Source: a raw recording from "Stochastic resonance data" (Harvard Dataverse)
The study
The authors patch-clamp isolated rabbit sinoatrial node (heart pacemaker) cells, inject sine-wave or noise currents of different amplitudes, and image calcium, to examine the role of stochastic resonance in these cells.

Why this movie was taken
It is one of forty calcium recordings, each with a first period without noise as its own baseline; some may be repeat trials on one cell. Here the cell is under perforated-patch current clamp. There is no stimulus from 0 to 10 s (frames 1-250); white-noise current, listed amplitude 50 pA, is injected through the pipette from 10 to 20 s (frames 251-500). No drug is listed. Left: calcium indicator fluorescence (dye not recorded), grey. Right: same field as smoothed dF/F, black 0 to white 0.42, relative to each pixel's slowly varying 25th percentile; movement or focus shifts also show here. 500 frames, 40 ms each, each averaging 4 camera frames (rate inferred from the voltage trace), binned 2x2. Pixel size unknown; voltage not shown. Other cells or debris may be in view; a straight horizontal step or fine grid is probably a camera artefact. The stack may have been filtered in time.

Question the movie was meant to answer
What does calcium do in the cell without stimulation, and does its activity differ, in timing, size or location, during the noise current?

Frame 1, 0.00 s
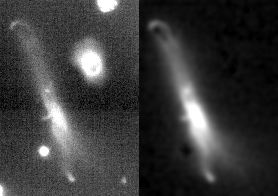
The long, thin cell is an isolated rabbit sinoatrial node cell, a pacemaker that can normally fire without any external command. In such cells, known from other work, ryanodine receptors on the sarcoplasmic reticulum release small local calcium signals during diastole. The sodium-calcium exchanger extrudes that calcium and carries inward current, which, with the funny current and calcium channels, brings the membrane to threshold. The action potential then opens L-type channels and triggers release along the whole cell, and SERCA and the exchanger clear the calcium. Injected white noise will jitter the membrane voltage, testing whether weak random input can help a subthreshold or irregular oscillator fire.

With no stimulus yet, the cell already has raised calcium: dF/F is above its own baseline from tip to tip, strongest in the thick middle, which probably includes the nucleus and more cytoplasm in the light path. This cell-wide pattern fits an action-potential-triggered transient better than a local release, but one frame cannot show whether calcium is rising or falling, or exclude a slow decline from the start of recording. The bright rounded body nearby shows almost no dF/F, so it is probably a damaged cell or debris with steady fluorescence.

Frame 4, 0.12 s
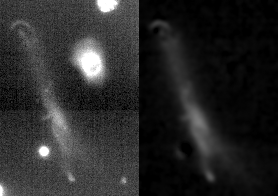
The cell is clearing a calcium transient, so the first frame caught it at or just after its peak. dF/F falls together from tip to tip, and the thick middle drops from the top of the display range to well under half of it in 0.12 s. That speed rules out the slow decline from recording onset that I left open earlier, and it strengthens the case for a transient triggered by a spontaneous action potential, since no current is being injected.

The fall is modest at first and then steepens. Probably L-type influx and ryanodine-receptor release are shutting off as the membrane repolarizes, leaving SERCA to reload the sarcoplasmic reticulum and the sodium-calcium exchanger to extrude the rest. No separate calcium wave travels along the cell. The middle remains highest, consistent with its higher starting level. The thin crescent at one tip fades less and lies beside a dark patch, so part of that signal is probably slight cell movement.

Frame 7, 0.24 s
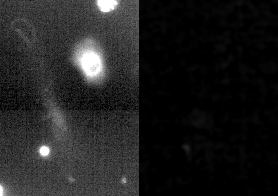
The cell finishes clearing its calcium and enters diastole. By 0.24 s dF/F is back near baseline along the whole length, about a quarter of a second into the recording. The thin arms empty first and the thick middle last, leaving a faint patch there at 0.20 s that is almost gone now. The middle started higher, but thin arms also have more membrane per volume for sodium-calcium exchange. If the nucleus lies in the middle, its calcium must diffuse out before SERCA and the exchanger can remove it, so it would lag.

The crescent at the far tip fades with the transient, and the small bright body beside the cell shifts slightly as calcium falls. This supports movement there, probably relaxation after a weak twitch, rather than local calcium release. No local diastolic release stands out yet, although brief, small ones could be lost in 40 ms averaging and smoothing.

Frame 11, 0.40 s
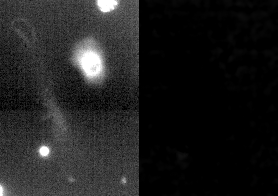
The cell is resting in diastole, with no new release visible. The faint remnant in its thick middle is gone by 0.28 s, and dF/F then stays at or below the display floor along the whole length. The raw fluorescence of the middle still seems to dim slightly to 0.40 s, so SERCA and the exchanger are probably still removing a little calcium, though dF/F cannot show values below its baseline.

In pacemaker cells generally, this is when the sarcoplasmic reticulum refills and its ryanodine receptors recover, before local releases resume late in diastole. The quiet here fits that refractory phase, but voltage is not shown, and releases too small or brief for 40 ms averaging could be missed.

The only persistent signal hugs the edge of the small round body beside the cell and moves to another side by 0.40 s. That fits a small shift of the body, from late relaxation or drift, rather than calcium release.

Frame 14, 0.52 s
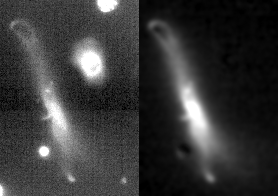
The cell fires again without stimulation, and its calcium starts unevenly. At 0.44 s, dF/F rises first in a patch where the thick middle meets the arm with the ring-shaped end, with a faint extension into that arm, while the rest stays at baseline. By 0.48 s calcium is up nearly tip to tip, and by 0.52 s it is much higher, strongest in the middle. The patch is probably a late-diastolic local release that helped drive the membrane to threshold through sodium-calcium exchange. It could instead be the first site to respond to an upstroke caught late in the exposure; the patch ends near the camera step, so row timing could sharpen that edge. The near-simultaneous spread favours an action potential over a propagating wave.

Roughly half a second separates the two transients, about 2 Hz, plausible for rabbit pacemaker cells. The small body shifts again, supporting a twitch. The rim of the ring-shaped end brightens in raw fluorescence too, so my crescent signal was probably largely real calcium, not just movement.

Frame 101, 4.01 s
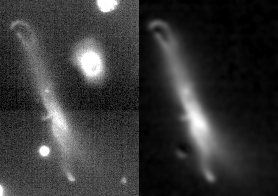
The cell keeps pacing itself at about 2 Hz without stimulation, and its beats keep starting at one place. From 0.44 to 3.85 s, eight successive beats all begin where the thick middle meets the arm with the ring-shaped end, 0.44-0.52 s apart. In the latest one, the whole cell is quiet through 3.81 s, a faint spot appears at that junction at 3.85 s, and by 3.89 s it is strong while both arms are still at baseline. By 3.93 s the release has grown through the middle while both arms are barely raised; by 4.01 s calcium is high from tip to tip.

The head start of about two frames over the arms and the patch's spread past the camera step make row timing, which I raised earlier, a less likely explanation. More probably, this site has many or easily triggered ryanodine receptors, and its exchanger current helps reach threshold before an action potential recruits the arms. Growth of the patch before recruitment fits the local wavelets, relayed between neighbouring receptor clusters, described in sinoatrial cells (PMC11592670). An early action potential with stronger coupling in the middle remains possible without voltage.

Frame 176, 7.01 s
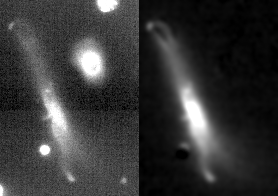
The cell still paces itself at about 2 Hz without stimulation, but its leading release site has moved. The beat starting near 4.4 s still leads from the junction of the thick middle and the ring-ended arm; the next five, from 4.93 to 6.89 s, all lead from within that arm, deepest at 5.37 s. In the latest beat, the transient that was high at 6.57 s clears by 6.81 s, so SERCA and the exchanger keep up at this rate. A faint release appears in the arm at 6.89 s and by 6.93 s lengthens to the edge of the middle, while the middle and opposite arm stay at baseline. By 7.01 s calcium is up from tip to tip.

Five consecutive starts in the arm look more like a slow change in local readiness, such as store load, than an independent chance choice each beat. The patch at 6.93 s ends at the camera step, so row timing may sharpen that edge, but it cannot explain the confined signal 40 ms earlier.

The arm's own peak is lower in most of these beats than at 4.01 s, while the middle stays bright. Arm receptors that have already released are probably partly refractory, or their store partly spent, when the action potential arrives. The interval between beats stays at 0.48-0.56 s, so a new leader does not visibly alter the pace.

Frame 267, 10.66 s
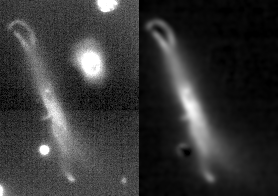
The cell moves its leading release site again, and does so before any current is injected. After the run of starts in the ring-ended arm, the beat at 7.41 s begins at the arm's junction with the thick middle. The beats at 7.98, 8.50 and 9.02 s begin within the middle, the second at its far end, and the one at 9.54 s nearer the junction. Noise therefore cannot be needed for a start in the middle; changing local store load or ryanodine-receptor readiness is the more likely cause.

Noise begins at 10 s without visibly disrupting the calcium cycle. The first beat in it starts at the junction at 10.06 s, and its transient is almost cleared by 10.42 s. At 10.54 s faint release appears at two spots in the middle, the stronger toward the far end. By 10.58 s they have merged into one middle-wide signal with both arms near baseline, and by 10.66 s calcium is up from tip to tip. The signal crosses the camera step, so row timing cannot explain it. Intervals here stay near 0.5 s, as before the current.

The middle is dimmer and the ring-ended arm brighter than at 7.01 s. This is the reverse of the arm-led beats and fits the same rule: the region that releases first probably has less left to give when the action potential arrives.

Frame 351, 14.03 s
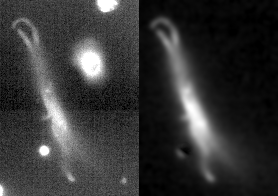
About two seconds into the noise, the cell makes a local release that fails to become a beat. After ordinary starts at 10.98, 11.50 and 11.94 s, calcium rises at the far end of the thick middle at 12.34 s, only 0.40 s after the last start. It fills the middle by 12.38 s, shifts toward the ring-ended arm as it fades, and is gone by 12.63 s without raising that arm. This looks like a short calcium wave passed between ryanodine receptors, with exchanger current too weak, or L-type channels too little recovered, to drive an action potential.

The cell then stays quiet until 12.87 s, so strong starts are about 0.92 s apart instead of about 0.5 s. That next beat is dim mainly in the middle, roughly a third below its neighbours, while the arms reach nearly their usual level. The middle had just released and the arms had not, so it was probably still reloading. The early release may thus have both spent the local store and reset the calcium clock, although one event cannot show that noise provoked it.

Rhythm resumes at 13.31 s. A very faint spot at the ring-arm side of the middle at 13.83-13.87 s is perhaps another failed release. At 13.95 s a much stronger one begins in the ring-arm half of the middle, and by 14.03 s calcium is high from tip to tip, with the middle bright again.

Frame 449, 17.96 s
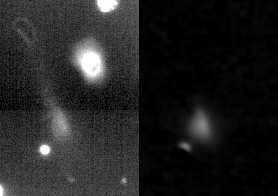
The cell keeps beating through the noise but somewhat more slowly. The seven starts from 14.51 to 17.96 s are 0.48-0.64 s apart, and intervals since 13.95 s average about 0.57 s, near 1.75 Hz, against about 0.5 s before the current. Every start seen here is followed by a tip-to-tip transient, except the newest, whose recruitment is not yet visible.

All these beats begin with release in the thick middle, though at 15.59 s a weaker second spot also lights in the ring-ended arm. From 16.23 s the starts lie toward the end farthest from that arm. The preceding beat shows the sequence: release is confined to that end at 17.39 s, spreads through the middle at 17.43 s, is tip to tip by 17.52 s and nearly cleared by 17.72 s. The signal at 17.96 s is again at the far end and confined on both sides, so row timing alone cannot explain it.

Starts in the middle already occurred near 8-9 s without current, so their location is not specific to noise. Injected current should depolarize such a small cell almost uniformly, so the site more likely follows local ryanodine-receptor readiness and store load. The slower pace could come from noise, but also from slow drift of the cell.

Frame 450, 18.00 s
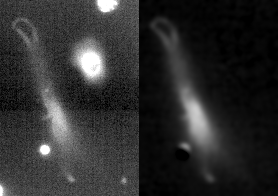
The cell turns its local start into a whole-cell beat within one 40 ms frame, supplying the recruitment still missing at 17.96 s. Calcium is now up along both arms, out to the ring-shaped end and the small opposite tip. The ring-ended arm rises almost evenly instead of fading with distance from the start site. A calcium wave passing between neighbouring ryanodine receptors would probably be too slow for this, so an action potential most likely opened L-type channels along the membrane and triggered release everywhere.

The brightest zone now spans most of the thick middle and extends toward the ring-ended arm, beyond the original patch. Release there has caught up with the early site, or that region simply holds more store and cytoplasm.

During the noise, then, this beat keeps the local-then-global sequence of baseline. Noise could have helped the membrane reach threshold, but without voltage, one beat cannot show that.

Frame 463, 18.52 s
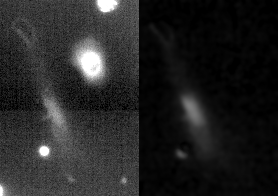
The cell completes its beat, then again releases calcium early in the thick middle without, so far, recruiting the rest. The transient is strong from tip to tip at 18.08 s and almost cleared by 18.28 s. By 18.36 s a spot appears at the far end of the middle, near the previous beat's start site and only about 0.40 s after it began. The release fills much of the middle by 18.44 s, but by 18.52 s it is weaker and centred closer to the ring-ended arm. This closely repeats the failed release of 12.34 s in site, prematurity and direction.

The shift looks like a short calcium wave: ryanodine receptors ahead are recruited while the origin shuts down and clears. One feature differs from 12.34 s. At 18.48 s both arms rise faintly and almost evenly out to their ends, the ring-ended arm by roughly an eighth of a normal beat. Such a distant, even rise is hard to explain by the wave or by light spilling from the middle, which was as bright at 12.38-12.42 s while that arm stayed flat. A weak or premature depolarization, opening few L-type channels or finding stores poorly recovered, probably reached the whole cell. Noise may have helped or opposed it, but voltage is not shown and two events cannot implicate it.

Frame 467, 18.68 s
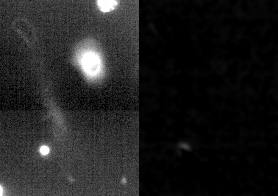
The cell ends its early release without a strong whole-cell transient. By 18.56 s the arms and the far end of the thick middle have nearly emptied, and the patch toward the ring-ended arm fades in place until it is gone by 18.68 s. The wave advances no further, probably because neighbouring ryanodine receptors or their stores had not recovered, while SERCA and the exchanger cleared the calcium.

The faint arm signal fades with the release and was therefore not the start of delayed recruitment. Its brief, even appearance still fits a weak cell-wide depolarization better than the tail of the wave, and the neighbouring body's shift is compatible with a small twitch relaxing.

The last strong tip-to-tip rise began about 0.7 s ago, already longer than the 0.48-0.64 s spacing of the beats just before it, so the calcium rhythm has faltered for a second time during the noise. Both lapses follow a release that came about 0.4 s after a beat's start. Recovery from the last beat was probably too incomplete for full recruitment. Whether noise provoked the early releases cannot be separated from chance.

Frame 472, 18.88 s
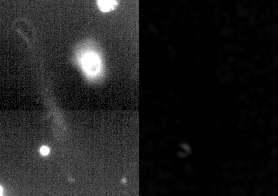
The cell stays in diastole for another 0.2 s and still makes no strong whole-cell transient. Its middle and both arms remain at the dF/F floor, with no local release standing out. The last full beat began at 17.96 s, so the gap is now about 0.92 s, already equal to the one that followed the failed release at 12.34 s.

The present early release began at about 18.36 s, roughly 0.5 s ago, and this quiet is about as long as an ordinary diastole here. That release therefore probably reset the calcium clock: it spent part of the sarcoplasmic reticulum's store and left ryanodine receptors refractory, so SERCA must reload before they can fire again. After the first failed release the next beat began about 0.53 s later, which suits this idea. Noise hyperpolarizing the membrane could also delay the next beat, but voltage is not shown. A start in the next few frames would favour the reset; longer silence would suggest a deeper failure.

The small round body's changing edge signal still fits slight movement, not calcium release.

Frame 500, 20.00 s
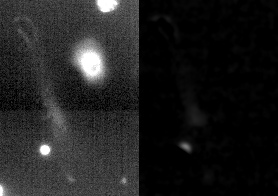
The cell recovers from the early release and makes two whole-cell beats before the recording ends. Calcium rises in the middle at 19.00 s, about 0.64 s after the early release began, and is tip to tip by 19.12 s. This ends the gap of about 1.04 s between strong starts and supports a reset of the calcium clock over a deeper failure. As after the first lapse, this beat is dim mainly in the thick middle, about a third below usual, while the arms reach nearly their normal level. The region that released early was probably still reloading its store.

The next beat follows after a typical pause: a faint spot appears at the far end of the middle at 19.60 s, release fills that end by 19.68 s, and by 19.72 s both arms are recruited. The middle is bright again, which suggests a reloaded sarcoplasmic reticulum. SERCA and the exchanger nearly finish clearing by 20.00 s, leaving a weak remnant in the middle, perhaps nuclear calcium.

Across the noise period, strong beats keep the local-then-global sequence, but are slower on average, less even and interrupted twice by early releases. Their starts within the middle are not new, because the site had already moved there near 8 s. Noise could explain the lapses and slowing, but so could drift or chance.

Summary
This isolated sinoatrial cell cycles calcium by itself. A local release in diastole, probably through ryanodine receptors, precedes a near-simultaneous rise along the cell, most likely an action potential opening L-type channels. SERCA and the sodium-calcium exchanger then clear the calcium, the arms emptying slightly before the thick middle (0.00-0.28 s). Without stimulation the rhythm is steady: 19 beats start from 0.44 to 9.54 s, every 0.44-0.56 s (mean 0.505 s, SD 0.04 s). The leading site moves in runs: the middle's junction with the ring-ended arm (0.44-4.4 s), within that arm (4.93-6.89 s), back through the junction (7.41 s), then the middle (7.98-9.02 s).

During noise the local-then-global sequence persists, but 17 strong starts average 0.60 s apart (SD 0.16 s). Much of the difference comes from two early releases, at 12.34 and 18.36 s, that stay mostly in the middle and fail to become full beats. Strong beats resume at 12.87 and 19.00 s, about 0.53 and 0.64 s after those releases began, which fits a reset of the calcium clock better than a deeper failure. Pacing continues to 20 s.

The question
The movie answers this partly. Without stimulation, calcium rises in regular whole-cell transients with local starts. During noise, timing differs most clearly. The first five beats keep the baseline pace (10.06-11.94 s, 0.44-0.52 s apart); later beats are slower (about 0.57 s apart from 13.95 to 17.96 s), with gaps of 0.92 and 1.04 s around the two failed releases. Counting those releases as cycles, starts average 0.53 s apart, close to baseline: mostly, some cycles fail to become beats. Size varies more, with two failed events and dim middles in the beats that follow them. Location does not clearly separate the periods, because starts had moved into the middle before the current; noise-period starts mostly stay there. One trial without voltage or a recovery period cannot separate noise from drift. This already-rhythmic cell cannot show noise rescuing firing. Other 50 pA recordings suggest that the starting state matters: an irregular, slow cell (606) made about twice as many whole-cell transients during noise, while a fast, regular one (618) became slightly slower and less even.

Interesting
1. Both early releases start at the far end of the middle about 0.40 s after a beat's start, move toward the ring-ended arm and die. The next beat is then dim by about a third in the middle but nearly normal in the arms. Local store depletion would explain this, though incomplete receptor recovery could too. At 18.48 s, unlike 12.4 s, the arms rise faintly and evenly, perhaps from a weak depolarization. The pattern rests on two events; simultaneous voltage and store-calcium imaging, with repeated trials, would test it.

2. The leading site moves in runs of several beats, and the region that leads tends to peak lower, most clearly in the baseline beats and in the thick middle. Early release probably leaves local receptors or stores partly unavailable to the action potential. I am fairly sure of the movement, but not its cause. Faster imaging with voltage clamp at diastolic potentials, then ryanodine-receptor labelling, could map preferred sites.

3. The thick middle clears last, with remnants at 0.20 and 20.00 s and a small slow tail in averaged baseline beats. Nuclear calcium may lag behind cytosolic calcium, although out-of-focus light could contribute. I am unsure; a nuclear stain with confocal line scans would distinguish these.

